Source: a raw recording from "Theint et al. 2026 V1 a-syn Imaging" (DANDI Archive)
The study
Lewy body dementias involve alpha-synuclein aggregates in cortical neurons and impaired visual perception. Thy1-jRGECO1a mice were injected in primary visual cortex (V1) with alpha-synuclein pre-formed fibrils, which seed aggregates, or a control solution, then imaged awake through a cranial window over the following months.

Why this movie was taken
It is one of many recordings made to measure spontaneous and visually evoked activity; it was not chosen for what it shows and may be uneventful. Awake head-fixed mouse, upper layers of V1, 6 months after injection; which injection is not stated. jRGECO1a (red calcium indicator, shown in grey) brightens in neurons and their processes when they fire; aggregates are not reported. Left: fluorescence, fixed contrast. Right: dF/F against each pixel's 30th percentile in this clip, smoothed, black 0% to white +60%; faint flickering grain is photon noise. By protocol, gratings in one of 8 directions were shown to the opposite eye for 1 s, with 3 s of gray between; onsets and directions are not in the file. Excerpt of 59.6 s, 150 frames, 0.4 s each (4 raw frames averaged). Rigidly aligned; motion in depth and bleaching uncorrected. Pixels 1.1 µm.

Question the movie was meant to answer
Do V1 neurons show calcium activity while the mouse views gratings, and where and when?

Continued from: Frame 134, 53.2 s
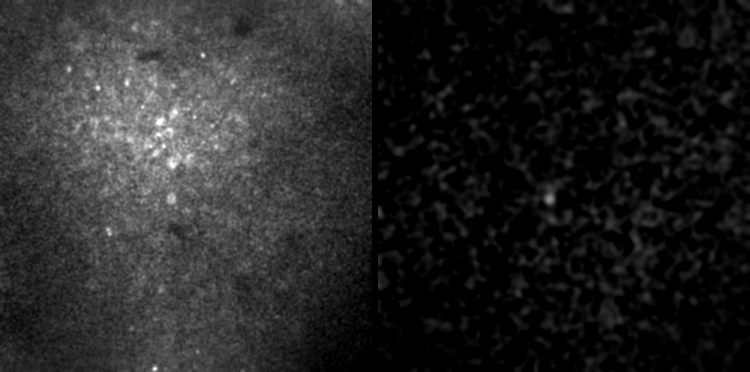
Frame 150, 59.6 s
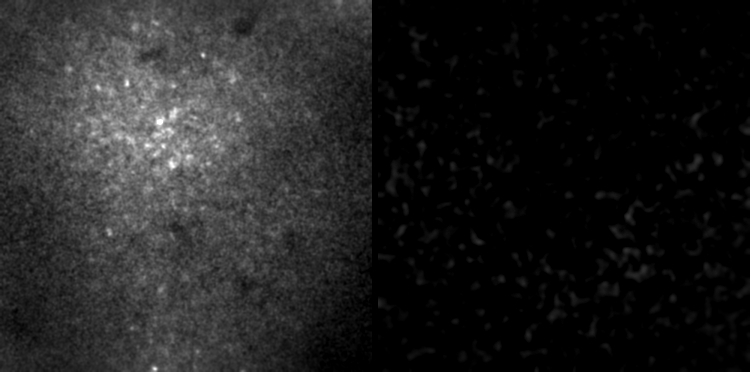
V1 neuropil makes small broad calcium rises, then ends the clip near rest. dF/F is raised at 54.4 s, most in the lower and left parts, almost absent from 55.2 to 56.0 s, slightly raised again around 57.2 s, and low at 58.4 and 59.6 s. Shared input or arousal could drive this.

The body below the cluster dims by 53.6 s, brightens again at 54.0 s and is gone by 55.2 s, which fits a neuron firing two short bursts. Another soft body, to its lower left, is active at 54.4 and 54.8 s, where it was already active near 33 s, and a third in the upper right is active at 54.4 s. A cell at the upper left fires at 58.8 and 59.2 s while the neuropil is quiet, and is almost gone by 59.6 s.

Overall, the clip shows sparse but clear local activity in soma-sized bodies, several firing more than once at the same place. The field-wide changes are probably neuropil activity, but without grating onsets none can be called visually evoked.

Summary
Excitatory neurons in upper V1 admit calcium when they fire; jRGECO1a brightens on binding it and, in V1 neurons of Thy1-jRGECO1a mice, halves in about 0.11 to 0.18 s as calcium is cleared (PMC6181368). Most signal here comes from neuropil, the mesh of dendrites and axons.

The neuropil rose and fell across the field, with peaks near 1.2, 4.0, 10.0, 20.8, 27.2, 30.8, 44.8 and 52.4 s, and ended near rest. The falls, even those within 0.4 s, are no faster than the indicator allows. Steady puncta and dark gaps mostly kept their contrast within noise, so depth movement is unlikely to be the main cause, though small shifts near 13.2 and 52.4 s are possible.

Against this background, soma-sized bodies (about 9 to 13 µm) fired briefly and at different times: about 90 transients at some 60 places, about 20 of them active more than once. A typical one kept about 29% of its signal after 0.4 s and 10% after 0.8 s. Activity waned: 28, 9, 27, 12, 8 and 8 transients in successive 10 s blocks. The low points of fluorescence also sank about 4%, probably partly bleaching.

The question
Yes for activity; probably, but not provably, for a link to the gratings. The clearest neurons are two at the upper left (5.6 to 6.4 s), one near the top left (3.6 to 4.0 and 24.4 to 25.2 s), one at the left edge of the cluster (10.8 to 11.2, 18.8, 30.8 and 42.8 to 43.2 s), the upper-right cell (10.4 s), the ring-shaped cell in the cluster (44.4 and 52.4 s) and the body below it (1.2, 32.4 and 53.2 s).

The field-wide signal repeats weakly at the gratings' 4 s interval: a 4 s pattern explains about 20% of its variance, against 2 to 8% for other periods from 2.4 to 5.6 s, which random signals of similar smoothness rarely match. The same measure gives 28 to 79% in five other recordings from the study. The pattern is clear in the second half but not in the first half alone, and lows such as 13.2 and 48.8 s do not fit it. Without onsets, no single response can be called visually evoked, and direction preference cannot be judged.

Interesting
1. Local transients are commoner when the neuropil is raised (correlation about 0.5), yet some cells fire when it is quiet (24.8, 43.2, 53.2, 59.2 s). Shared input may recruit many cells while others are driven by inputs of their own. Neuropil responses to gratings are known to be coherent over 200 µm and more reliable than those of nearby cells (PMC5519560). Confidence is moderate for the pattern, low for the cause. Pupil and running records with grating onsets would test it.

2. The average 4 s cycle has two peaks, about 2 s apart, before a shared trough. This could be responses to grating onset and offset, or to onset and then arousal, although a 1 s grating predicts peaks 1 or 3 s apart. Confidence is low. Stimulus timestamps would settle it.

3. A ring-shaped cell in the cluster fires at 44.4 and 52.4 s, each time with a field-wide rise. It may be strongly coupled to shared input, or share a stimulus preference with much of the mesh. Two events give low confidence. Longer recordings with known directions would separate these.

